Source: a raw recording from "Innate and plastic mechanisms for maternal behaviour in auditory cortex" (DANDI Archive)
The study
Virgin female mice can learn to retrieve isolated pups while co-housed with a mother and litter. The authors imaged calcium in excitatory or inhibitory neurons of auditory cortex during pure tones, pup calls and calls morphed in tempo, to ask how much of the sensitivity to pup calls is innate and how experience and oxytocin shape it.

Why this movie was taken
It is one of many recordings covering different mice, stages and sound sets, not chosen for what it shows. NV33 (C57BL/6) was a naive virgin, then co-housed and tested for retrieval every 12 h; here she had just begun to retrieve. Pup calls with changed inter-syllable intervals were played; the session label suggests a set made from call j1a, listed as non-prototypical. Sound times are not stored, so brightness changes cannot be matched to sounds. One grey panel shows a calcium indicator (type not recorded) in inhibitory neurons in vivo; a cell brightens as calcium rises with firing. 232 frames, about 0.26 s apart, 0–59.14 s; an excerpt (raw frames 164–397 of 2020). Running mean of 3 frames (0.8 s), light smoothing, fixed contrast, 1.5-fold enlargement; brief events are blurred. Motion and bleaching are uncorrected. Scale not recorded; the view may be rotated or mirrored.

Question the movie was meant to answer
Do inhibitory neurons change in brightness during this period of call playback, which ones, when, and together or separately?

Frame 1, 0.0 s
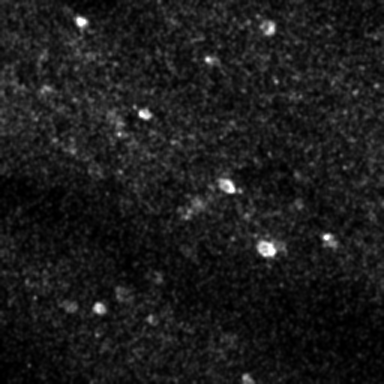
Inhibitory neurons of the auditory cortex make up roughly a fifth of cortical neurons. They release GABA onto excitatory cells and each other, and so set how strongly, and with what timing, the network answers a sound. In other work, parvalbumin cells give fast, broadly tuned inhibition, while somatostatin cells act more slowly on dendrites; these frames cannot tell the subtypes apart. Spikes open voltage-gated calcium channels, and the indicator brightens as calcium enters, then fades over about a second as pumps clear it. The experiment asks whether calls with altered syllable timing recruit these cells in a female that has just begun to retrieve, when oxytocin and experience may be reshaping inhibition.

At the start, about ten scattered somata stand out from faint neuropil, the sparse spacing expected of interneurons. Two of the brighter cells show a pale rim around a darker centre, as when indicator fills cytoplasm but stays out of the nucleus. Several others are barely above background, including a dim soma touching the brightest ringed cell. One frame cannot separate firing from indicator level or focal depth, so the bright cells may simply express more. The darker tracts are probably vessel shadow or poorly labelled tissue. This frame is the baseline for judging change.

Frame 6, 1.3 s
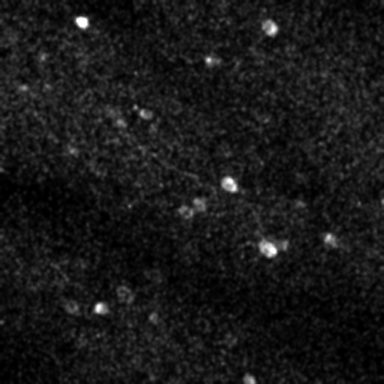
The tissue most likely moved through the focal plane during this second, so most of these changes cannot yet be read as inhibitory firing. Several cells change in different ways at once. The brightest ringed soma loses its dark nuclear centre, as if now cut away from its nucleus, while two neighbouring faint patches resolve into separate ringed somata. The compact bright soma up and to the left of centre fades within about half a second to a dim one. The soma nearest the upper-left corner instead brightens by about a third, peaking near 0.8 s, which a short burst of firing could produce. All the cells also drift slightly together, as brain tissue does with breathing or movement.

A thin neurite, probably a dendrite or axon, comes into view by 0.3 s. It spans from a faint body beside the fading soma almost to the central bright neuron, so either cell could own it. Its far part then fades first, as expected of a slanted process crossing the plane. A calcium signal is possible, but spike-driven calcium normally spreads along a dendrite within milliseconds. The fading soma could still be clearing calcium, but the cells rise and fall at different times, so no shared recruitment is evident.

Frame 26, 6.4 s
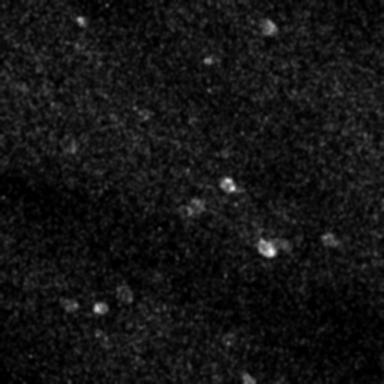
Several inhibitory neurons are settling to a dimmer state, most simply because calcium is being cleared after firing in the first second or two. The soma nearest the upper-left corner fades most: it is already past its peak at 1.3 s, halves in about a second and declines slowly after that. The upper-right neuron stays bright until about 2 s and then loses roughly a third, and the bright lower-left soma and the adjacent ringed pair also dim, while the brightest ringed neuron changes little. The thin neurite is gone by 2.0 s.

A fast drop followed by a slow tail fits indicator decay, and the unequal losses argue against bleaching alone. The central neuron adds to this: it dims by about a third until 3.6 s, regains its earlier brightness by 5.4 s and falls again, so it may have fired a second time. A change of focus remains possible, because the central and brightest neurons show darker nuclear centres again and part of the fading could be a different slice through each cell. My earlier view that no shared recruitment was evident now looks too firm, because several cells fall together from 1.3–2 s. The right-hand spot mostly declines, and no cell shows a sustained new rise.

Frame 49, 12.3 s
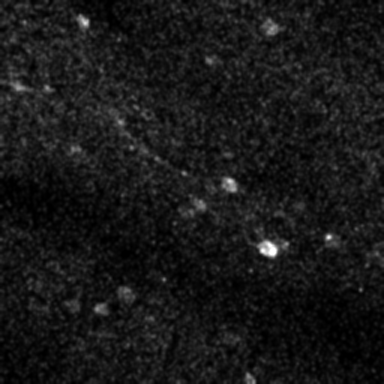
The brightest, the central and the right-hand inhibitory neurons probably all fire again here, but on different time courses. The central neuron dims until about 7.2 s, recovers by some 70% within a second and holds steady until about 11.8 s. The right-hand cell brightens with it, gaining a compact bright spot on a fainter body, so the two may share input. The brightest neuron climbs more slowly, peaks near 11.3 s and is still bright at the end, as sustained or repeated spiking would allow. Its nuclear centre also fills in, so a slightly different slice through the cell may contribute. The adjacent ringed pair shows no matching early rise.

The last second looks more like tissue movement. A long, beaded neurite emerges between 11.3 and 12.3 s along the same line as the one seen at 0.3–1.3 s, from the left cluster toward the central neuron but stopping short of it. Other fine processes emerge at the left, the soma nearest the upper-left corner brightens, the central neuron dims, the somata shift slightly together, and the lower-left cells dim. An active axon could light up this fast, but such simultaneous, mixed changes favour a return to an earlier focal plane.

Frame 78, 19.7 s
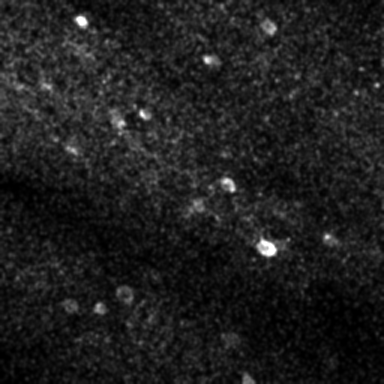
A group of inhibitory neurons probably fires together at the end of this interval, the clearest candidate so far for shared recruitment. Between 18.4 and 19.7 s the soma nearest the upper-left corner, the compact soma left of centre near the top, two neighbouring cells in the left cluster, the central neuron and the brightest neuron all brighten. The surrounding neuropil rises too, as expected if their dendrites and axons also fill with calcium. It climbs most steeply around the left cluster but also, by less, across the rest of the tissue. Common input could drive this, from a call or a change in arousal, but the frames cannot say which.

Recruitment is unequal: the adjacent ringed pair stays flat, the upper-right neuron brightens only briefly, and one ring of the lower-left trio has only begun to gain. The unequal gains argue against a uniform brightness change, though a local focal shift could still contribute.

Before this, the central neuron probably falls nearly silent: from about 11.8 s it dims, with one brief rebound near 14 s, to about a quarter of its level by 16.4 s, and then recovers. The other rings stay visible meanwhile, which favours a real fall in calcium. The beaded neurite is gone by 13.6 s, as the lower-left cells sharpen, supporting the earlier reading of tissue movement.

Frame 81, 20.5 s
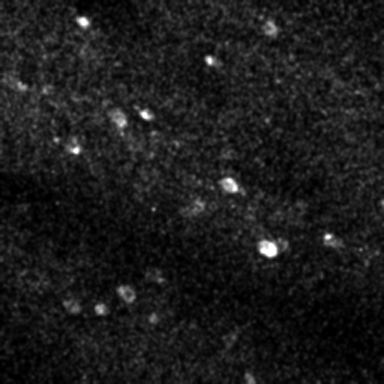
The recruited inhibitory neurons keep their calcium high while the neuropil around them fades, most clearly by 20.5 s. The central neuron, the compact cell of the left cluster and the small cell at that cluster's lower edge brighten further, mostly by 20.2 s, while the soma nearest the upper-left corner is past its peak and loses about a fifth. This split is expected after shared firing: thin dendrites and axons, with more membrane per volume, usually clear calcium faster than somata. The neuropil signal also pools many unseen processes, so it need not follow these cells.

One ring of the lower-left trio now brightens by about 40%, later than the others, and keeps its outline as it does so. It may be a late recruit. Tissue movement probably adds to the gains, however. The somata shift slightly together, the nuclear centres of the central and brightest neurons fill in, the dim neighbour of the brightest cell becomes a ring, and two faint bodies emerge near the trio. Shared recruitment therefore remains plausible, but part of it could be a plane that cuts brighter tissue.

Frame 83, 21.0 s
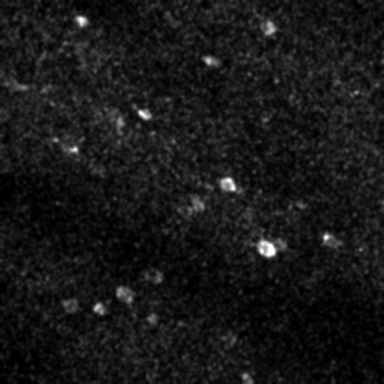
The recruited inhibitory neurons begin to lose their calcium signal together, as expected once shared firing ends and pumps clear calcium. The soma nearest the upper-left corner, the compact soma left of centre near the top and the cells of the left cluster all dim by 21.0 s. The adjacent ringed pair, which did not join the rise, changes little in brightness. The late-brightening ring of the lower-left trio peaks near 20.7 s and is still high, so it lags the others. This match between the cells that rose and those that now fall modestly strengthens the case for shared recruitment, with one cell joining late.

Tissue movement still contributes. The larger left-cluster cell loses its rounded outline within half a second, too much for calcium clearance alone to explain. Dark nuclear centres return in the central and brightest neurons while one fills in within the trio, a faint body near the trio becomes a ring, and the somata drift together. The brightest neuron's rim stays bright, so its apparent loss is probably mostly a different slice, perhaps with calcium still high.

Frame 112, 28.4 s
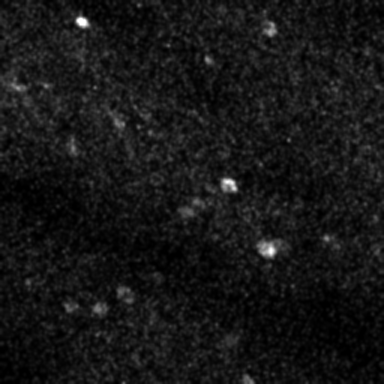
The inhibitory group completes its decline, and then a smaller subset probably fires again. The compact left-cluster cell drops most, falling to a faint, partial outline by 22.3 s and staying dim. The small cell at the cluster's lower edge also dims early, while the central neuron declines until about 26.4 s. Such staggered falls suit cells clearing different calcium loads, or some still spiking. The two faint bodies beside the lower-left trio also vanish by 22.3 s, so a new focal plane probably adds to the early losses. A weak rise near 24.3 s in the brightest neuron, one of the adjacent ringed pair and the neuropil interrupts the quiet.

The soma nearest the upper-left corner then brightens from about 26.4 s, roughly tripling by 28 s, and the central neuron doubles between 26.4 and 28.4 s. The compact left-cluster cell and the compact soma near the top do not rise with them, so the earlier group does not act as a fixed unit. Separate inputs could explain this. Tissue movement may contribute: the long neurite reappears briefly near 27.6 s, as the upper-left soma climbs, and the adjacent ringed pair dims as the central neuron rises. The upper-left soma also brightened while that neurite was in view at 0.8 and 12.3 s, so some of its gain may come with that plane.

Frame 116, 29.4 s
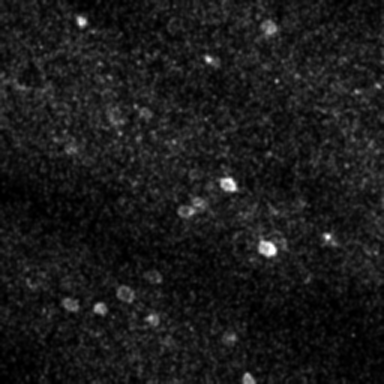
The tissue most likely moves back through the focal plane here, so the widespread brightening is not good evidence of shared inhibitory firing. From 28.9 to 29.4 s the lower-left trio and the adjacent ringed pair sharpen into clear outlines, the dim neighbour of the brightest neuron becomes a partial ring, and the two bodies beside the trio reappear. A process at the far left fades over the same period, while the larger left-cluster cell changes from a streak to a ring. Firing would not redraw outlines this way.

The right-hand spot and the small compact soma near the top brighten most, so added calcium is possible there, but their timing matches the shift. The upper-left soma dims as the others sharpen, through clearance or a different slice. The central neuron stays bright throughout, which favours calcium still being high.

Those same two bodies also emerged around 20.5 s, so focus probably contributed more to that group's apparent recruitment than I allowed.

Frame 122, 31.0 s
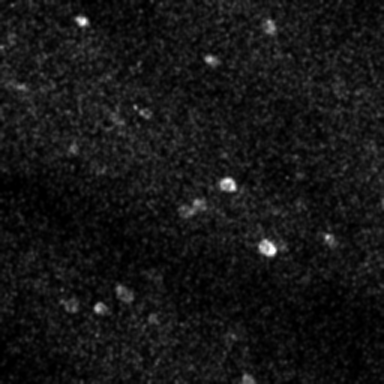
Inhibitory neurons and their processes probably share another brief calcium rise, after which the tissue shifts out of the plane again. The neuropil brightens from 29.4 s, peaks near 30.0 s and fades by 31.0 s, a time course that fits a short burst of firing followed by clearance. The gain is largest around the left cluster, about half, and about a fifth elsewhere, so the rise is not confined to that cluster. The compact left-cluster cell brightens with it as a clear ring at 29.7–30.0 s, then partly dims. The central neuron also peaks at 30.0 s, and the soma nearest the upper-left corner rebounds by about 40% to 30.5 s, so both probably took part on top of their earlier activity.

Focus explains some of this. The two bodies beside the lower-left trio are brightest near 30 s and then fade, the adjacent ringed pair and parts of the trio lose their crisp rims, and the brightest neuron's dim neighbour nearly disappears. The right-hand spot broadens into a fainter body, supporting a cell edge or process crossing the plane over purely local calcium.

A neuropil rise also accompanied a tissue shift near 20 s. Arousal or body movement could drive both, but that is a guess.

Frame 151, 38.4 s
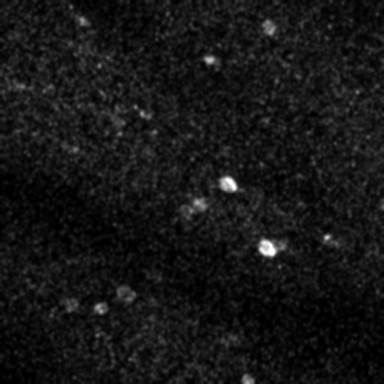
The central inhibitory neuron probably falls nearly silent and then fires again, repeating on a slightly larger scale its fall and recovery around 16 s. It dims by about a third from its 30 s peak to 32.3 s, then faster, and near 35 s is only a diffuse trace at about a seventh of that peak. It begins to return by 35.6 s, is strongly bright by 37.1 s and brighter still at 38.4 s. A fall spread over about five seconds is slower than clearance after a single burst, so its spiking probably waned gradually, and the quicker recovery fits renewed spiking. The adjacent ringed pair and the lower-left trio stay visible throughout, so a plane shift across the whole field cannot easily explain the swing. The loss of the cell's outline at its dimmest still allows some local movement.

The right-hand spot fades and returns on a similar schedule, and the small compact soma near the top dips around 33.5 s, so some input may be shared. The brightest neuron gains about a third from 36 s as the central neuron recovers, so it may be recruited too, while its neighbour becomes clearer from 34.8 s, probably through a changed slice. The upper-left soma instead ends dim as the central neuron peaks, which again argues against a fixed group.

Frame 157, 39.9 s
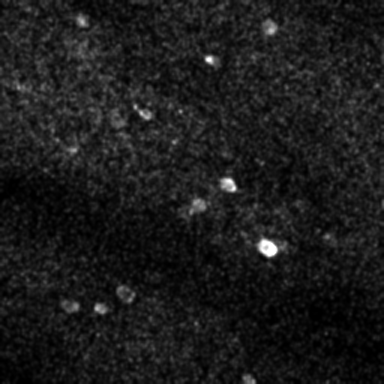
The left-cluster inhibitory neurons and the neuropil around them probably begin another shared calcium rise, while the tissue also shifts. The compact cell of that cluster fades to a trace by 39.2 s, returns as a streak at 39.4 s, and by 39.9 s is a bright ring with a short process, probably a proximal dendrite. The larger cell beside it also becomes a faint ring, and the neuropil brightens from 39.7 s. The small compact soma near the top rises too, and the upper-left soma begins to.

Two other cells brighten on their own schedules. One of the adjacent ringed pair gains about a third by 38.9 s, before the neuropil, and the brightest neuron continues its slow climb. The central neuron dims modestly from its peak, as expected if its firing has slowed, so it does not join this rise.

Focus contributes: the lower-left trio gains clearer outlines, the other member of the adjacent pair fades so that the two look like one body, and the right-hand spot becomes a faint, broad patch. This is the third large neuropil rise accompanied by a tissue shift, after those near 20 and 30 s. That fits movement-linked arousal, but equally a plane that simply cuts brighter tissue.

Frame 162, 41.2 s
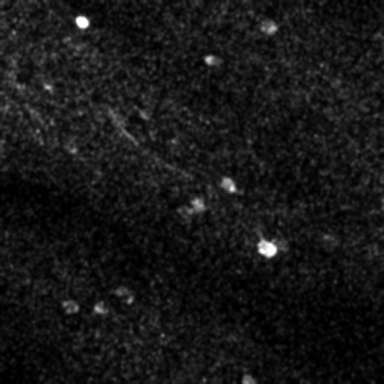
The inhibitory neuron nearest the upper-left corner probably fires strongly, starting with the shared rise and then outlasting it. Its soma begins to brighten as the left cluster and neuropil do, climbs steeply from 40.2 s and is a solid, intense body by 41.2 s. Much of that rise comes by 40.7 s, while the lower-left trio still keeps its outlines, which favours added calcium. Continued or repeated spiking could sustain such a climb after its partners have turned down. The central neuron meanwhile dims modestly, as if clearing calcium.

The left-cluster rise ends quickly. The neuropil peaks near 40.2 s and fades, and the compact cell holds until about 40.5 s, then shrinks to a trace. The brightest neuron tops out near 40.4 s. Clearance may contribute, but the tissue is also moving: from 40.7 s a long neurite emerges where the larger cell lay, the trio's rings break up, and a short process appears at the brightest neuron. The neurite runs toward the central neuron, like the one at 0.8, 12.3 and 27.6 s, so the same depth has probably returned. The upper-left soma brightened each of those times too, so part of its gain could come from that depth rather than from firing. The streak I assigned to the larger cell near 29 s may have been part of this neurite.

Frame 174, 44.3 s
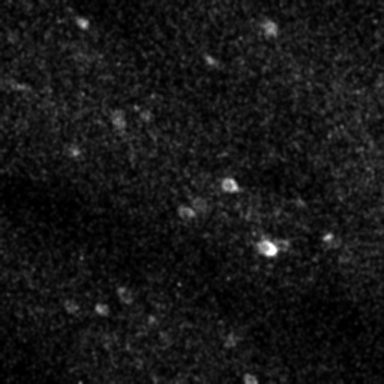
The inhibitory neuron nearest the upper-left corner probably stops its strong firing, while the central neuron may be recruited again. The upper-left soma peaks near 41.7 s and declines steadily from there, losing about a quarter by 43 s and dropping fastest between 43.5 and 44.3 s. A decline over two to three seconds suggests that spiking tapered off, or that a large calcium load was cleared. The long neurite is gone by about 42.8 s, before the soma has lost most of its signal, which favours calcium as well as focus. The central neuron dims until about 43 s, then nearly doubles as a ring by 44.3 s, and the right-hand spot returns from 43.8 s. The two have now risen together several times, near 8, 30 and 37 s as well.

Tissue movement could produce part of this. By 44.3 s the larger left-cluster cell and two bodies beside the lower-left trio emerge, the brightest neuron's neighbour becomes a partial ring, and one of the adjacent ringed pair fades as the other sharpens. The upper-left and central neurons have now traded places twice since 38 s. Mutual inhibition is conceivable, but both rose at 28.4 s and near 30 s, so separate inputs or a changing slice are simpler explanations.

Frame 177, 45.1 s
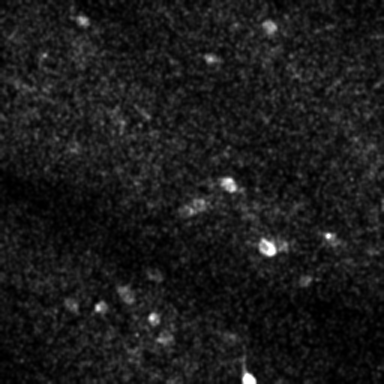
The tissue is most likely moving to another depth, bringing one inhibitory neuron at the lower edge into view that may also be firing. That cell is a dim ring until 44.5 s, then by 44.8 s a solid, intense soma with a thin process, probably a dendrite, and it stays so at 45.1 s. A burst of spikes could raise calcium this fast in soma and dendrite together, but a plane that newly cuts along the process could also do it. If the signal then fades with the process still in view, firing becomes more likely.

Elsewhere, focus explains more. The two bodies beside the lower-left trio sharpen, further faint bodies appear beside them and below the right-hand spot, the adjacent pair becomes two rings, and the left-cluster somata dissolve into streaks. The nearer of those two bodies brightens steadily, so added calcium is possible there. The neuropil also brightens, but this time most around these lower cells and even in the dark tract, and least around the left cluster, so it differs from the rises near 20, 30 and 40 s and fits new tissue entering the plane. The central neuron stays bright and the right-hand spot climbs with it, while the upper-left soma remains dim.

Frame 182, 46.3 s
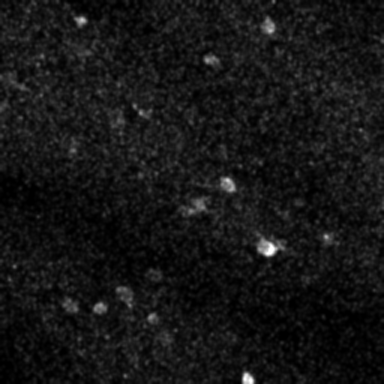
The tissue most likely keeps drifting through the focal plane, while a few inhibitory neurons may also be clearing calcium. The lower-edge neuron loses its thin process by 45.6 s, yet its soma stays intense until about 46 s and has lost only about a quarter by 46.3 s. A thin dendrite can clear calcium before its soma, but so abrupt a loss fits the process leaving the plane better, so the test I proposed for firing is not met. The soma's persistent brightness still allows high calcium, or simply strong labelling.

The nearer body beside the lower-left trio is a better candidate for a brief response: after its earlier rise, it fades steadily from 45.3 s yet keeps a compact outline, while the trio stays clear as rings. Its companion and the body below the right-hand spot nearly vanish, however, and the adjacent pair blurs into one patch, so focus contributes. The central neuron loses about a third and the right-hand spot fades by nearly half, perhaps as their firing slows together.

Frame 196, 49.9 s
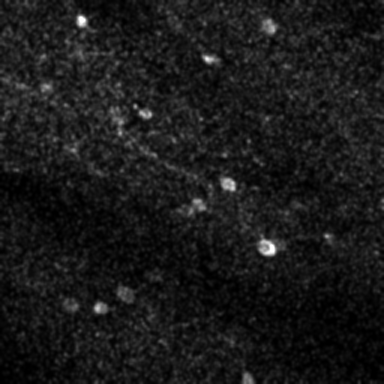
The inhibitory network stays fairly quiet until about 48.6 s, and then several neurons probably share another calcium rise. The brightest neuron sinks to its lowest level so far by 48.4 s, about half its 40 s peak, as if its firing had waned. The upper-left soma, also at its dimmest then, rebounds from 48.9 s and is intense by 49.9 s. The compact soma near the top, the compact left-cluster cell and the neuropil around it rise with it, and the brightest neuron partly recovers. The central neuron stays bright without a matching jump, and the trio changes less, so recruitment again looks selective.

Tissue movement accompanies it: the brightest neuron regains its dark nuclear centre, its neighbour fades, and the long neurite returns, appearing to run from the larger left-cluster cell toward the central neuron. It may be that cell's process. The lower-edge neuron falls quickly to about half by 46.8 s and slowly after that, by clearance or a changed slice.

This is the fourth large rise around the left cluster, after those near 20, 30 and 40 s, although none came near 10 s. Spacing of about 10 s could reflect regular call playback, but slow vessel oscillations, known at 0.05–0.25 Hz in awake mouse cortex [PMC12361817], or arousal could also move tissue at that pace.

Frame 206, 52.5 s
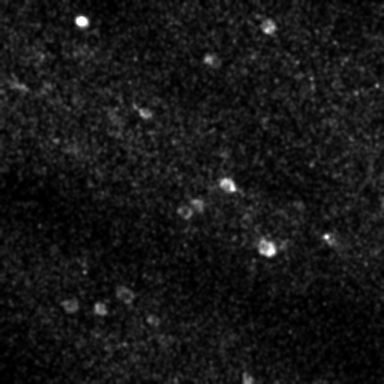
The inhibitory neuron nearest the upper-left corner probably fires strongly again, while the shared calcium rise around the left cluster fades. That soma becomes a solid, intense body by 50.4 s, peaks near 51.5 s and shrinks only slightly by 52.5 s, so sustained spiking is plausible. The left neuropil peaks around 50.4–50.9 s and is low by 52.5 s. The compact left-cluster cell peaks later, around 51.2–51.5 s, then dims along with the compact soma near the top.

Focus explains part of this. The long neurite is clearest at 50.2–50.7 s, tapering from the larger left-cluster cell, which supports its being that cell's process. It and a separate far-left process fade in step, and by 52.5 s the adjacent pair becomes two rings and a body beside the trio reappears. The upper-left soma has brightened every time this neurite has come into view, so depth may add to its gain. It also outlasts the neurite, though, as it did near 42 s, and that part is better explained by calcium.

The central neuron dims until about 50.7 s, stays low for a second and rebounds by 52.5 s as the right-hand spot returns, another of their repeated joint rises. The upper-left soma remains intense meanwhile, which weakens the mutual-inhibition idea.

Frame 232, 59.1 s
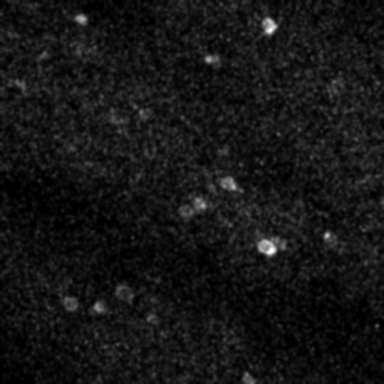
The inhibitory neurons end the excerpt by taking turns rather than firing as one group. The neuron nearest the upper-left corner is still intense at 53.5 s but dim by 54.8 s, a fall that fits calcium clearance after its spiking stops. The central neuron meanwhile climbs to one of its highest levels at 54.8 s, with one of the adjacent ringed pair gaining about two-thirds by 55.6 s. The central neuron stays bright until 56.8 s, probably through continued firing, then drops to less than half by 58.1 s. The right-hand spot is already weaker at 56.8 s, so the two again follow similar but not identical courses. The upper-right neuron brightens slowly from about 55 s and steeply near 57 s, doubling to a level close to that of the first two seconds, and stays bright to the end. The compact soma near the top flares briefly near 58.1 s.

Tissue movement continues: the largest sideways shift of the excerpt comes between about 56 and 59 s, the adjacent pair merges and separates again, and the brightest neuron's neighbour comes and goes. The lower-left trio remains visible, which favours a real calcium fall in the central neuron. The upper-right gain is less certain, since a changed slice could contribute.

The left cluster and its neuropil stay low. The excerpt stops before another rise at about 10 s spacing could be tested, and without sound times none of these changes can be assigned to calls.

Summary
Cortical inhibitory neurons release GABA onto excitatory cells and each other, shaping how strongly and when the network responds. Their spikes admit calcium, which brightens the indicator until pumps clear it.

Here, individual neurons probably fired in changing combinations rather than as one fixed group. The left cluster and its neuropil rose near 20, 30, 40 and 50 s, each time with tissue movement. Neuropil elsewhere rose too, by 10–30% against 50–75% around the cluster. The neuron nearest the upper-left corner joined or followed all four rises and also brightened at 0.8 and 28 s; it was intense at about 41–43 s and 50–53.5 s, then fell over one to three seconds. The central neuron faded to a trace twice, at 16.4 and 35 s, recovered each time and dropped again by 58.1 s. The upper-right neuron was bright in the first two seconds and again from about 57 s. The brightest neuron was always visible but varied about twofold, highest near 40 s and lowest at 48.4 s. The lower-left trio changed mostly in outline, apart from one cell dimming early and another brightening near 20.7 s. Shifting focus contributed to many changes.

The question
Partly. Inhibitory neurons do change brightness during playback, some together and some separately. The central neuron's two deep falls and recoveries are the best evidence, because nearby rings remained visible and its level did not follow the upper-left neuron's (correlation near zero). The upper-left neuron's bouts are strong but less secure: each came as one long neurite entered the plane, so depth may add to them, although the two longest outlasted the neurite. Shared rises near 20, 30, 40 and 50 s involved subsets of cells plus the neuropil, but movement weakens them; at 20.5 s, previously faint bodies appeared alongside the brighter cells. At 45.1 s the lower-edge neuron is intense with a process, which could be firing or a new slice. Without sound times, the movie cannot show that calls or their tempo caused any change.

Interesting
1. Neuropil, strongest at the left cluster, rose about every 10 s, with tissue shifts, though none came near 10 s and a different rise, strongest in the lower tissue, came at 45 s. In this mouse before co-housing, during pure tones, neuropil instead rose about every 5 s. That near-exact halving hints at regular playback, perhaps with sound-triggered movement, but slow vessel oscillations span both rates (0.05–0.25 Hz in awake mice, PMC12361817). Confidence is low to moderate. Sound times, pupil and running records, and a calcium-independent marker for focus could separate these.

2. The central neuron and the right-hand spot rose and fell together through most of the minute, with joint rises near 8, 20, 30, 37, 44 and 52 s (correlation 0.64, and 0.60 after removing shared neuropil changes). The spot sits on a fainter body, so it is probably a cell of its own sharing input, though it could be a process of the central neuron. Confidence is moderate that they covary and low about why. Volumetric imaging and a structural fill would test this.

3. The upper-left neuron stayed intense for about three seconds, twice. This could be sustained or repeated spiking, slow calcium clearance, or a depth that favours this cell. Confidence is moderate that calcium rose and low about the cause, because the display is saturated there. Unclipped raw traces, a focus marker, targeted electrical recording during imaging and subtype labelling would help.

